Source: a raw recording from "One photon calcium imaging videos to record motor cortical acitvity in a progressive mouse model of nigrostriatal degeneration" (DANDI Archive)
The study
The authors record primary motor cortex (M1) repeatedly in MitoPark mice, which gradually lose nigrostriatal dopamine neurons, and in controls, during a reach-to-grasp task. It asks how cortical activity and skilled movement relate to declining striatal dopamine.

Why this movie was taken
It is one of many recordings in this longitudinal set, not chosen for its content, and may be uneventful. Control mouse ncb1898, 18-week age point, moves freely; reach times are not given. Viral CaMKII-GCaMP6f in M1 excitatory neurons, listed as layer 5 intratelencephalic, brightens as calcium rises when a neuron fires. A head-mounted one-photon microscope views them from the side through a prism lens. Left: fluorescence with out-of-focus glow; any blood vessels look dark. Right: same field, local dF/F minus its 25 px blur, zeroed at each pixel's 25th percentile, from -0.2% (black) to +3.0% (white); field-wide changes are removed. Active neurons appear as bright spots, but vessel edges can also show with motion or width changes. Excerpt 0 to 59.45 s, 171 frames, each averaging 7 raw frames taken at 20 Hz (about 0.35 s), so faster events blur. No motion or bleaching correction applied here; scale not recorded; view may be rotated or mirrored.

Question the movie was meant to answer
Which places in this field change in brightness, when, and do they change together or separately?

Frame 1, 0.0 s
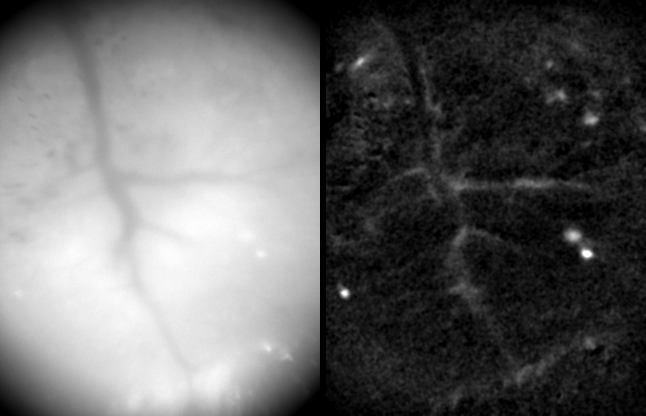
Layer 5 excitatory neurons of mouse motor cortex are being watched here through GCaMP6f. When such a cell fires, calcium enters through voltage-gated channels and the indicator brightens, then fades as calcium is cleared, over hundreds of milliseconds after a few spikes and longer after a strong burst, so a spot reports recent bursts rather than single spikes. Intratelencephalic cells like these project within the forebrain, to other cortical areas and prominently to striatum on both sides (PMC8906739), where dopamine shapes how their input is used. This control mouse still has its dopamine supply, and the excerpt asks whether its neurons fire together or independently.

At the start only a sparse subset is active. Two neighbouring neurons below the long side branch of the vessel are bright, as are two across the trunk: one near the edge of the view and one in the upper field. A looser group above the side branch is weaker, perhaps because those cells lie out of focus or fire less. Most of the field is quiet, although a resting neuron would be invisible here.

A branching vessel supplies or drains this tissue, its blood absorbing light. Its trunk and branches also stand above their baseline, which fits a small brain shift, with slightly narrower vessels or a focus change possible too; paired dark and bright edges along the upper trunk suggest the shift. I would not read those lines as firing.

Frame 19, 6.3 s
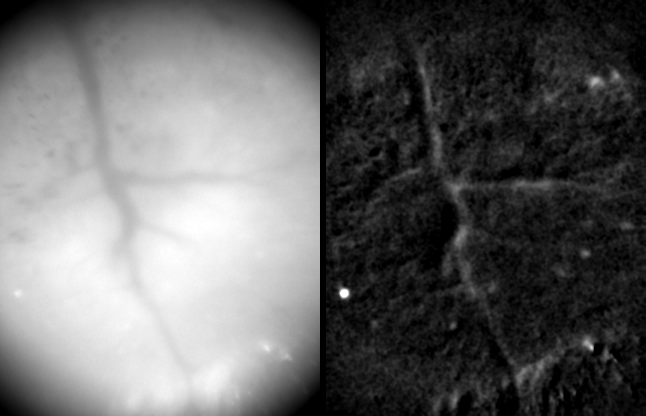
The excitatory neurons are firing on separate schedules. Of the neighbouring pair below the side branch, one loses most of its calcium signal within a second, while its partner fades over three to four seconds. That slow fade is smooth, so slow calcium clearance after a strong burst explains it as well as continued firing at a falling rate. Near 5.2 s both brighten again together, the partner more strongly, and it is weaker now. Other cells take short turns: cells above the branch and one beside the pair near 2.4 s, another below the branch near 3 s, and a small upper group from about 5.9 s. A neuron close to the upper trunk, on the other side, builds up from about 1 s, peaks near 2.8 s and fades slowly.

The neuron across the trunk near the edge of the view roughly doubles its signal in the first three seconds, to nearly 5%, and holds it there. A plateau that does not decay needs continuing calcium entry, so it is probably bursting repeatedly or firing without a break.

The tissue has now shifted slightly: the trunk gains a dark flank opposite a bright one, and streaks appear together at the lower tissue edge. These lines are displacement. The upper group stays compact and in place when the shift is allowed for, so it is probably firing.

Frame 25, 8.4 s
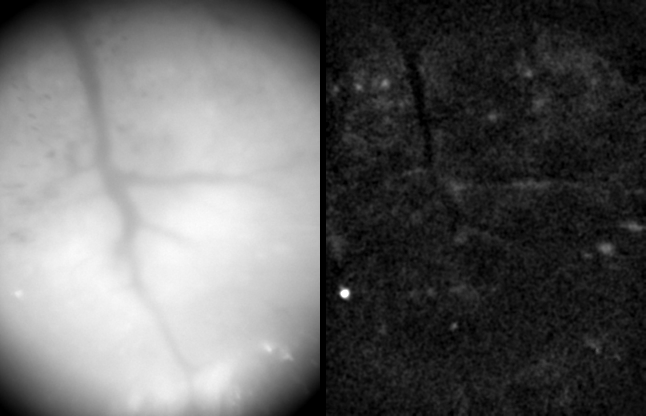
The excitatory neurons keep taking separate turns while the tissue settles back. The vessel's paired edges and the streaks at the lower tissue edge are strongest near 7.3 s, then mostly collapse by 8.4 s, and such a quick, shared return fits brain motion. The upper trunk is still dark along its length although little sideways displacement is left, so a focus change or slight widening fits it better.

The upper group behaves like firing cells: its members fade while the shift is still strong, and one peaks later than its neighbour, near 7 s. A cell just below the side branch lights for under a second. Beside the upper trunk, on the side away from that branch, a small cluster comes on around 7.3 s and outlasts the shift, so its members may share input. Another neuron, near the pair, brightens between 8.0 and 8.4 s, a fast rise typical of a burst.

The neuron across the trunk stays bright throughout, regardless of the shift, so motion does not explain its signal; it has probably been firing repeatedly.

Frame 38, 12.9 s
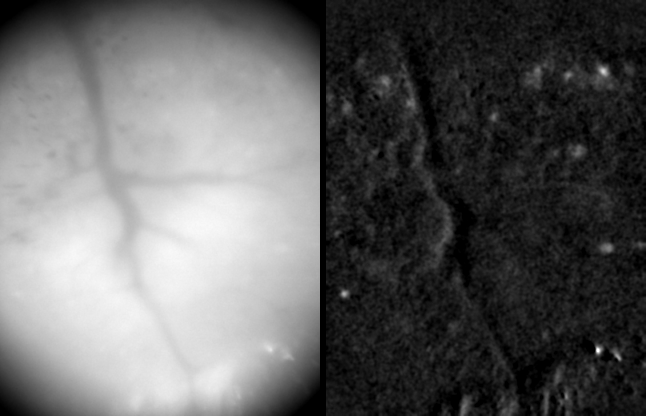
The upper group of excitatory neurons now enters a busier spell, with cells taking overlapping but staggered turns. Several come on between 9.1 and 9.8 s, one dominates at about 10.1 s, and another, farther from the trunk, climbs from 10.5 s to a peak near 11.9 s and is still bright now. Shared input may raise excitability across the group while each cell fires on its own schedule.

Below the side branch, the neuron nearer the field edge than the original pair, which came on at about 8.4 s, overlaps at 9.1 s with only one member of that pair; the other stays silent. The outer neuron alone fires strongly again at 11.5 s, then decays over the next second or two. Coupling among these neighbours is therefore loose at best.

The neuron across the trunk finally quiets. Its signal has been sagging gently since about 7 s, is still nearly 4% at 10.5 s, and then falls to about a third of that by 12.9 s. Its long firing run has probably ended, and the fall starts before the next tissue shift.

That shift builds from 12.2 to 12.9 s, restoring the trunk's paired edges and the lower-edge streaks, so the bright points beside those streaks are probably motion.

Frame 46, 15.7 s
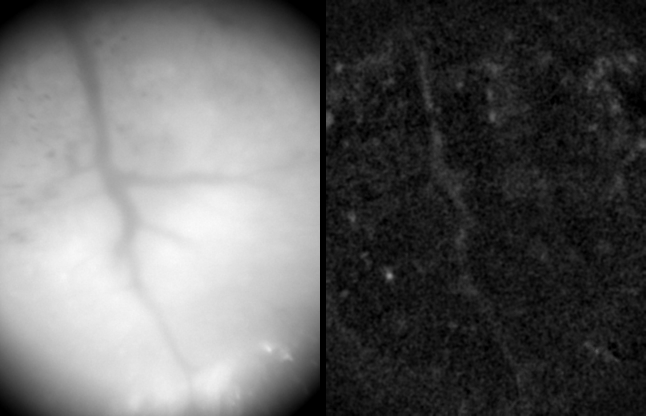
The upper excitatory neurons complete their busy spell, and a different set takes over before the field quiets. The far upper group stays active to about 15 s, then drops to a diffuse remnant by 15.7 s. A broad patch beside the upper trunk peaks near 14.0 s, while a cluster across the trunk from it lights from about 14.0 to 14.7 s. Both outlast most of the tissue shift, so they probably report firing, perhaps from briefly shared input.

Farther down on that cluster's side, the long-active neuron near the edge of the view loses the last of its signal as a neuron closer to the trunk, on from 13.3 s, holds steady and is now the brightest cell. The outer neuron below the side branch fades out; the original pair there was already silent. One cell above the branch stays dimly lit in the same place throughout, suggesting low, sustained firing.

The shift largely collapses between 14.0 and 14.7 s. The lower-edge points fade with their streaks, supporting motion. The trunk is now faintly above baseline without a dark flank, which could be residual displacement or slight narrowing.

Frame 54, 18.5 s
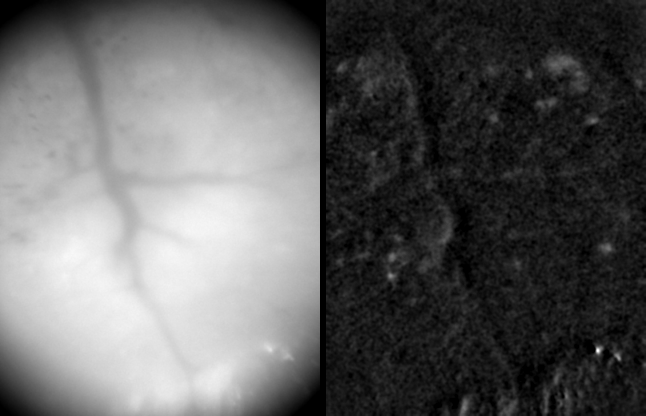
The excitatory neurons begin another staggered round of firing, and part of it precedes the tissue movement. At 16.8 s, when the vessel trace nearly vanishes, several upper cells and a cluster across the trunk are bright, so motion is unlikely to explain them. A cell near the field edge below the side branch is bright then too; its neighbour takes over at 17.1 s and fades over the next second or so.

Across the trunk, the neuron that dominated at 15.7 s persists but weakens slightly. A small cluster beside it flares from 17.8 s, one cell of it peaking at 18.2 s and already dimmed by 18.5 s, while the first neuron remains visible: close neighbours, different timing.

The brain shifts one way from 17.1 to 17.8 s and swings back past its resting position by 18.5 s, because the trunk's bright and dark flanks swap sides. The lower-edge points are therefore probably motion. The broad upper patch that appears with this reversal keeps its place when the swing is allowed for, so it is probably out-of-focus firing.

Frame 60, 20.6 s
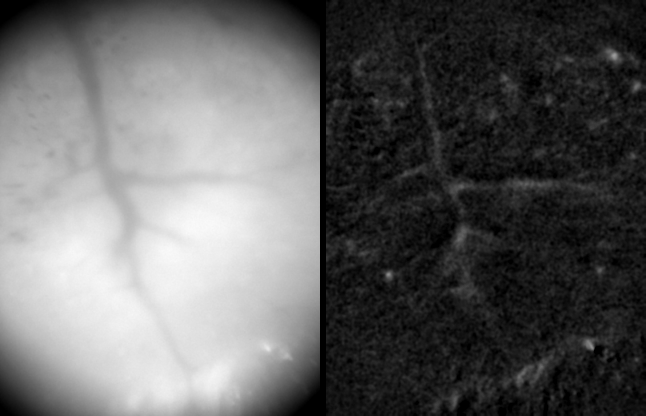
The excitatory neurons continue firing in turn, and two pauses in the movement help separate their calcium signals from tissue shifts. The broad upper patch is brightest around 18.9 to 19.2 s, then fades gradually, with a remnant at 19.6 s after the trunk's paired edges have nearly vanished, as calcium signal would and displacement would not. A cell near the field edge, by the far end of the side branch, brightens by 19.2 s, stays bright through that pause and fades by 20.3 s. Other upper cells follow: one peaks around 19.9 to 20.3 s, then a neuron in the far upper corner rises to dominate by 20.6 s.

Of the two close neighbours across the trunk, one fades by 19.2 s while the other remains visible throughout, suggesting repeated firing.

The brain shifts again at 19.9 s. By 20.6 s the whole vessel tree stands above baseline along with the lower-edge streaks; such a fast joint change favours displacement or a focus change over vessel narrowing.

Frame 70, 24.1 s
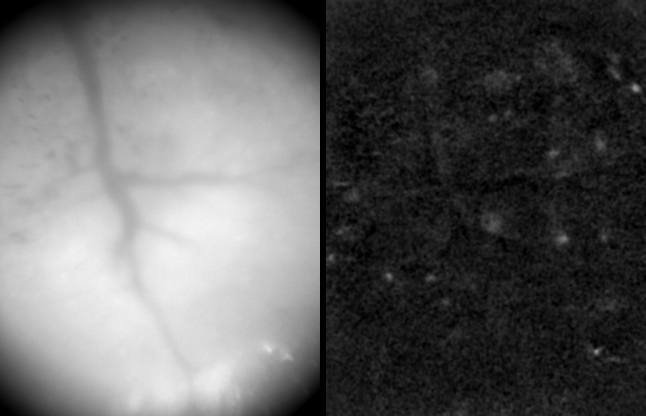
The excitatory neurons pass through a brief group episode, a lull and then a more scattered round of firing. As the tissue settles between 21.3 and 21.7 s, several upper cells near the field edge are bright together, then almost all fade by 22.4 s. They may have shared a short burst of input. A cell below the side branch fires separately and earlier: it is rising at 20.6 s, peaks near 21.0 s and is already dimming when the upper cells are strongest at 21.7 s.

New cells then take turns: one near the upper corner by 23.1 s, another above the branch at 23.4 s, and one below it at 24.1 s. A broad round patch between the trunk and side branch strengthens from about 23 s and persists after the vessel's paired edges vanish, so it is probably an out-of-focus neuron.

Across the trunk, one neuron remains visible throughout at a nearly constant level, suggesting repeated firing; a neighbour closer to the trunk joins by 24.1 s.

The vessel signal's collapse, return as paired edges along the side branch, and second collapse favour displacement over diameter change.

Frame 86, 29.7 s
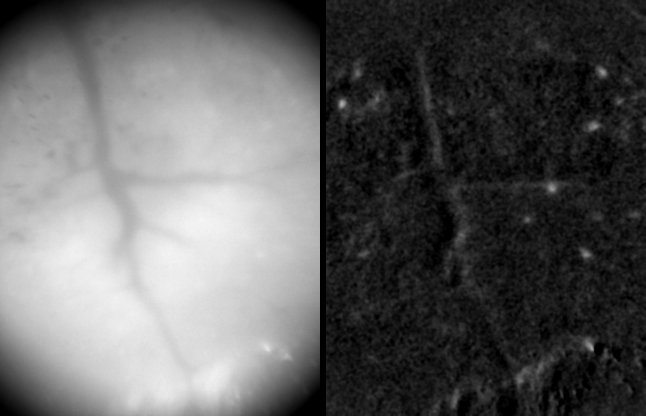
The excitatory neurons below the side branch fire in partly overlapping turns rather than as a block. One cell bursts at 24.8 s, a neighbour nearer the field edge becomes the brighter from 25.9 to 26.9 s, yet the first cell fires weakly again at 26.2 s, when its neighbour is at its peak, and returns strongly at 28.0 s. It then dims gradually over the next two seconds, a fade that calcium clearance after a strong burst could produce without further spikes. Motion is small at its peak. An upper pair near the field edge alternates more cleanly: one cell dominates until 26.9 s, its partner afterward.

Across the trunk, the long-active lower neuron fades by 25.9 s, ending a run that had held almost level, while a cell in the upper group lights by 28.0 s and others join it later. The broad patch near the trunk fades too, consistent with out-of-focus firing.

By 29.7 s the brain has shifted again, restoring the vessel lines and lower-edge streaks. A compact spot on the side branch far outshines that line and stays when the shift is allowed for, so it is probably a neuron.

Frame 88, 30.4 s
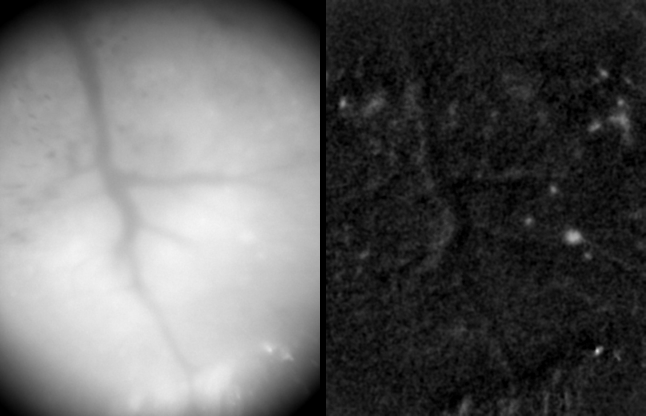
An excitatory neuron below the side branch fires a strong burst as its close neighbour nearer the field edge winds down. The new cell is silent at 29.7 s, moderate by 30.1 s and the brightest cell by 30.4 s, when a thin process leading away from it lights faintly too, probably a dendrite; it also shows in the raw fluorescence. GCaMP6f usually rises faster than this, so spikes probably kept adding calcium, while the neighbour's signal decays. Inhibition between them is possible, but independent timing would look the same.

The spot on the side branch behaves like a neuron: it persists, dimming slowly, after the vessel line around it has nearly gone. Near the upper field edge, activity also moves between cells, with one fading as a compact cluster comes on by 30.1 s and spreads by 30.4 s, perhaps several cells or a cell with its processes. Across the trunk, the upper cells mostly weaken.

The brain probably swings back past rest, as the middle trunk's bright and dark flanks swap sides.

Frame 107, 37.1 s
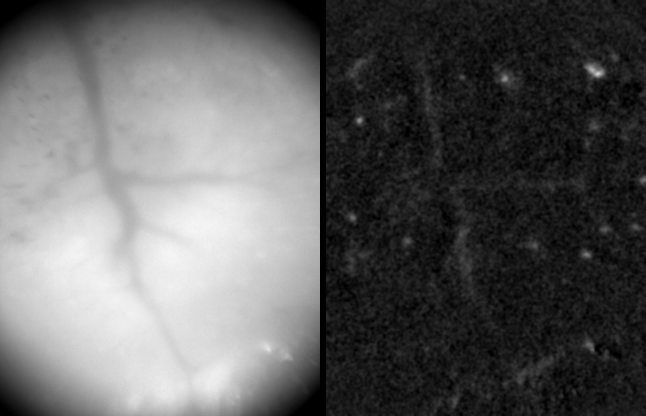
The excitatory neurons below the side branch trade activity again, with several separate bursts. The cell that burst at 30.4 s fades to about half by 31.8 s, fires again at 32.2 s and is nearly gone by 33.6 s. Its close partner brightens as that second burst fades, at 33.2 s, dims, then fires more strongly at 35.3 s and is weaker now. Repeated turns could reflect competition, but independent firing fits too.

The spot on the side branch weakens to 31.8 s, then flares from 32.2 to 32.5 s while the vessel trace is faint, which strengthens its reading as a neuron; its second burst begins together with that of the cell below it.

Upper cells near the field edge stay busy to about 33.5 s: two fire near 31.5 s, one becomes the brightest cell at 31.8 s, and another peaks at 33.2 s. After a lull, one farther up rises from 35.7 s to dominate at 36.8 s, while another nearer the trunk joins it. Across the trunk, a weak lower cell fades, and at 36.4 s an upper cell there lights sharply, followed by other spots.

The side branch's paired edges at 35.0 s suggest displacement. By 36.0 s the trunk is above baseline, and it still is now; a small shift of the whole field accompanies both moments, and the bright-dark pair at the lower tissue edge agrees, so movement is likelier than narrowing.

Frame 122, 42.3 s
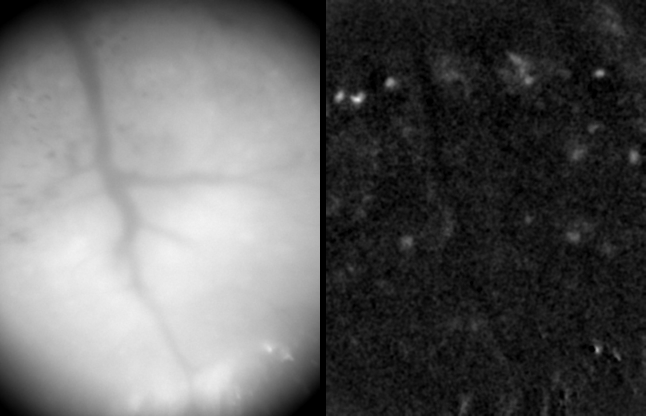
The excitatory neurons pass through a lull and then a new, partly grouped round of firing led by cells across the trunk. The upper cells near the field edge fade from 37.8 to 38.8 s. A neuron near that edge below the side branch flares at 37.8 s, and another farther down takes its turn at 39.2 s, holds through 40.2 s as if firing again, and dims by 40.6 s.

Across the trunk, two adjacent upper cells are on by 41.3 s, when the vessel trace has almost vanished, peak together near 42.0 s and are joined by a third nearby. Motion therefore does not explain the pair's onset; shared input might. Two cells below the side branch also brighten near 41.3 to 41.6 s. A lower cell across the trunk brightens separately at 40.9 s and fades by now, while one weakly active at 37.1 s returns. The broad patch beside the upper trunk also begins during the still moment, so it is probably out-of-focus firing.

The trunk line collapses by 37.8 s and returns as paired edges, strongest at 40.6 s, which favours displacement over narrowing. The tissue is slightly shifted again, but the newer elongated upper patch keeps its place when that is allowed for, so it too is probably firing.

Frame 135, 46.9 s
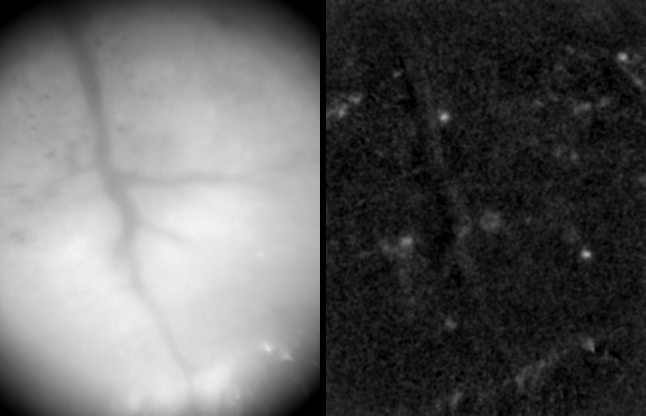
Two neighbouring excitatory neurons below the side branch hand activity over again, with a clear overlap. The first is weak at 43.7 s, then bursts and peaks near 44.4 s; a thin process running from it toward the field edge lights at 44.1 s, probably a dendrite or axon filling with calcium along with the cell body. Its partner is just visible at 44.8 s, is already the brighter by 45.1 s and peaks near 46.2 s, when the vessel trace has almost gone, so displacement cannot account for it. Sequential input or a local connection could produce this order, but so could chance.

Across the trunk, the upper group fades by 43.7 s, ending its shared episode. Lower down, two cells light together at 43.0 s while the tissue is still; one persists weakly. Another there is lost by 44.8 s and returns now. Beside the upper trunk, a neuron rises from 45.5 s to now, suggesting continued spiking.

The elongated upper patch narrows to a compact spot at 43.0 s, probably a real neuron. The brain jitters back and forth between 44.4 and 45.8 s, then is displaced the other way at 46.9 s as the trunk's flanks swap. The newest upper-corner spot rises over three successive frames and keeps its place through this, so it is probably a neuron.

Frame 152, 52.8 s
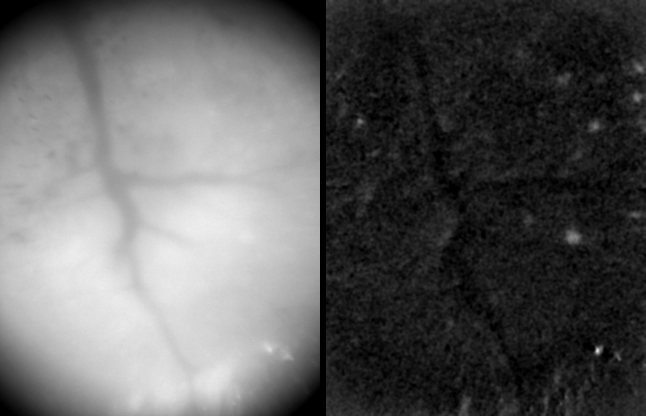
The excitatory neurons end one sustained run and begin a new staggered round across the trunk. The neuron beside the upper trunk stays bright through 49.7 s, weakens by 50.7 s and is nearly gone by 51.8 s. It keeps its place before and after the vessel lines surge, so it probably spiked repeatedly for several seconds. Below the side branch, the cell nearer the field edge fades by 49.0 s; its partner is silent at 51.8 s but strong now, another turn with a gap this time.

Across the trunk, the lower cluster is lost by 47.9 s. At 51.8 s, with the vessel trace almost absent, an upper cell there is sharply bright and a looser group below it glows, so these are probably firing, perhaps with shared input; both are now weaker.

The upper-corner neuron dims to 48.6 s, brightens again near 49.3 s and then fades slowly, so it probably fired a second burst. The brain probably shifts strongly at 49.7 s. The vessels are now darker than baseline, through displacement, defocus or slight widening; the bright lower-edge point accompanies streaks, suggesting motion.

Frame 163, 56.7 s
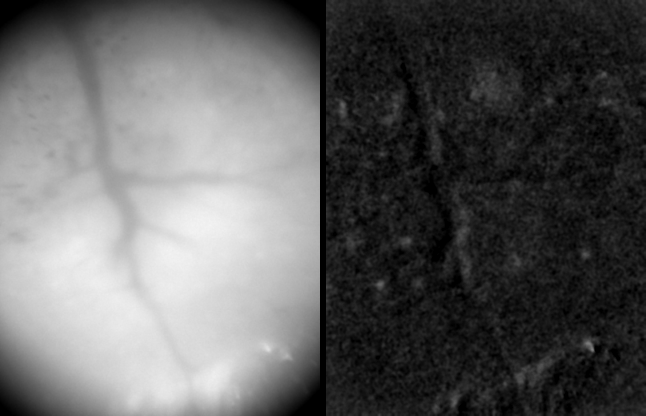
The excitatory neurons below the side branch hand activity over once more. The strong cell stays bright to 53.5 s, then loses calcium signal over the next second. As it dims, a close neighbour farther from the branch lights by 54.2 s, nearly fades at 55.3 s, flares at 56.0 s and is already weaker now, so it probably fired two bursts. A smaller cell nearer the trunk glows weakly until 55.3 s, suggesting sparse spiking.

Above the branch, one neuron is lost at 53.5 s and fires again at 54.2 s. It remains visible at 54.6 s, when the vessel trace has almost vanished, as does a bright upper cell across the trunk: displacement explains neither. Lower across the trunk, a small group lights in close succession: two cells peak at 56.3 s and a third at 56.7 s, when the first two are already dimming. They stay compact and in place when the tissue shift is allowed for, so they are probably firing, perhaps from briefly shared input. The broad patch beside the upper trunk also returns, probably out-of-focus firing.

The vessel's flanks swap sides between 55.3 and 56.7 s, favouring displacement over widening.

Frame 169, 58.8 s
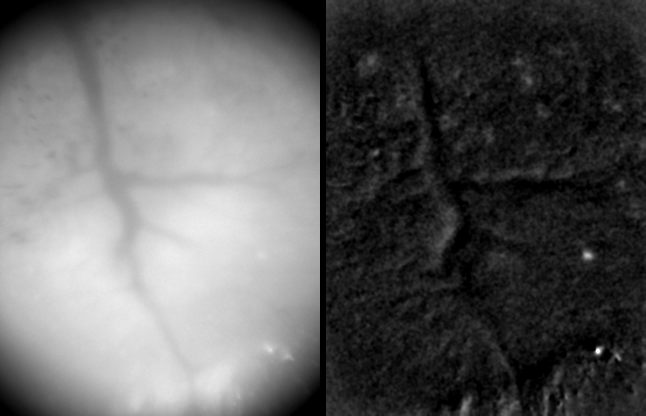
An excitatory neuron below the side branch fires another burst, probably the same cell that flared at 56.0 s. Its calcium signal is low by 57.4 s, returns at 57.7 s, peaks around 58.1 to 58.4 s and is only slightly dimmer now. It also shows in the raw fluorescence and leads the large tissue shift, so displacement cannot explain it.

Across the trunk, two adjacent upper cells near the field edge light in near-overlap, one dominant at 57.0 s and both clear at 57.4 s. They fade as another cell farther up rises to its peak at 58.4 s, suggesting staggered recruitment. The broad patch beside the upper trunk persists at 57.0 s, when the vessel trace is faint, supporting out-of-focus firing.

The lower group across the trunk fades to a faint remnant by 57.0 s as the tissue settles, ending its short shared episode. The trunk's flanks have now swapped sides, indicating another shift; the bright lower-edge points probably reflect it.

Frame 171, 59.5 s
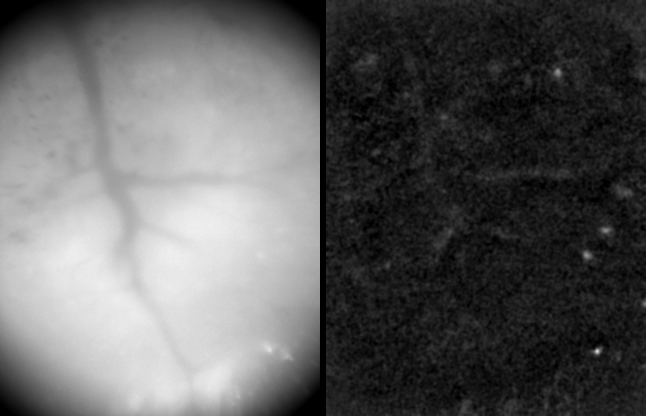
The excitatory neurons below the side branch end the excerpt with another overlapping handover. The cell that burst at 58.1 s steadily loses calcium signal, while a neighbour nearer the branch, silent at 58.8 s, appears by 59.1 s and is brighter now. A broader spot near the far end of the branch peaks at 59.1 s and is already weaker. In the upper field, two cells light at 59.1 s, but only one brightens further as its companion is lost. Close neighbours therefore still follow different schedules, whether from separate inputs or local interaction.

The brain settles quickly: the vessel's paired edges nearly vanish by 59.1 s, leaving faint lines now, so displacement cannot explain these onsets. Across the trunk, the upper patch persists and only dims, probably out-of-focus firing.

The bright lower-edge point dims with its streaks at 59.1 s and partly returns with a slight new displacement. It sits on a structure that is always bright in the raw fluorescence, and its changes through the clip follow the tissue's position almost completely, so it is motion of a fixed bright structure and not a firing neuron.

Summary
Layer 5 excitatory neurons in this control mouse's motor cortex fire in sparse, staggered turns. Spiking admits calcium, GCaMP6f brightens, and the signal decays as calcium is cleared, here with a typical time constant of about 1.4 s, so a fade of a few seconds need not mean continued firing. Two neighbours below the side branch are active at 0 s; the one farther from the branch is active again at 29.7, 46.9 and 59.5 s but silent at 15.7 s. Cells there often trade activity, with overlapping handovers around 44.4 to 46.2 s and at the end. Three neurons hold their signal far longer than one decay: one across the trunk near the edge of the view, which roughly doubles in the first 3 s, holds to about 7 s and falls steeply after 10.5 s; another nearer the trunk, almost level from 13.3 to 24 s; and one beside the upper trunk from about 45.5 to 49.7 s. All three probably spiked repeatedly.

Looser groups light close together near 9 to 10, 14, 16 to 17, 41 to 42 and, low across the trunk, 56.3 s, with lulls between, for example near 22.4 s. The brain also shifts repeatedly, by about one pixel or less, for instance near 7.3, 18.5, 49.7 and 58.8 s: the vessel's paired edges and lower-edge streaks appear together, swap sides or collapse quickly. I saw no lasting trend in firing.

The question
The movie answers much of it. Compact sites above and below the side branch, beside the upper trunk and across the trunk brighten mostly separately, for under a second to about twelve seconds, and stay in place when the shifts are allowed for. Comparing 0, 15.7, 29.7, 46.9 and 59.5 s shows one site recurring among changing partners. Small groups sometimes overlap, as near 21.7 and 41 to 42 s, but their members do not stay locked together; across about 70 sites no moment gathers more onsets than independent timing could give, and grouping overall is only slightly above chance. Vessel borders and lower-edge streaks change together, mainly from displacement, and the lower-edge points are fixed bright structures moving with them. Field-wide synchrony cannot be judged because shared changes were removed, and rapid sequences blur within 0.35 s.

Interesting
1. Neighbours below the side branch repeatedly hand over activity. This could reflect sequential input, local inhibition or chance. I am confident in the different timing, but not in an interaction: set against time-shifted copies, the original pair overlaps slightly more than expected, some other pairs slightly less, and no pair shows a reliable order of bursts within 2 s. They also brighten together near 5.2 s. With so few bursts, longer recordings, then stimulation of one cell while its neighbours are recorded, would be needed.

2. Some neurons stay bright for 4 to 12 s, which could mean sustained spiking supporting posture or an ongoing action. Because other cells here decay within a second or two, slow calcium clearance alone does not explain level plateaus, though unusual clearance in those cells is possible. Spike recordings alongside imaging, aligned to video of the mouse, would test it.

3. Some firing leads tissue shifts: upper cells and a cluster across the trunk are active at 16.8 s, before the shift at 17.1 s, and a burst below the side branch precedes the shift near 58.8 s. Over the whole minute, however, firing onsets neither lead nor follow the shifts within 2 s more than chance, so these examples are probably coincidence. Tissue shift is also a poor stand-in for body movement; head accelerometry and reach times across many bouts would give a fairer test of a role in preparing movement.

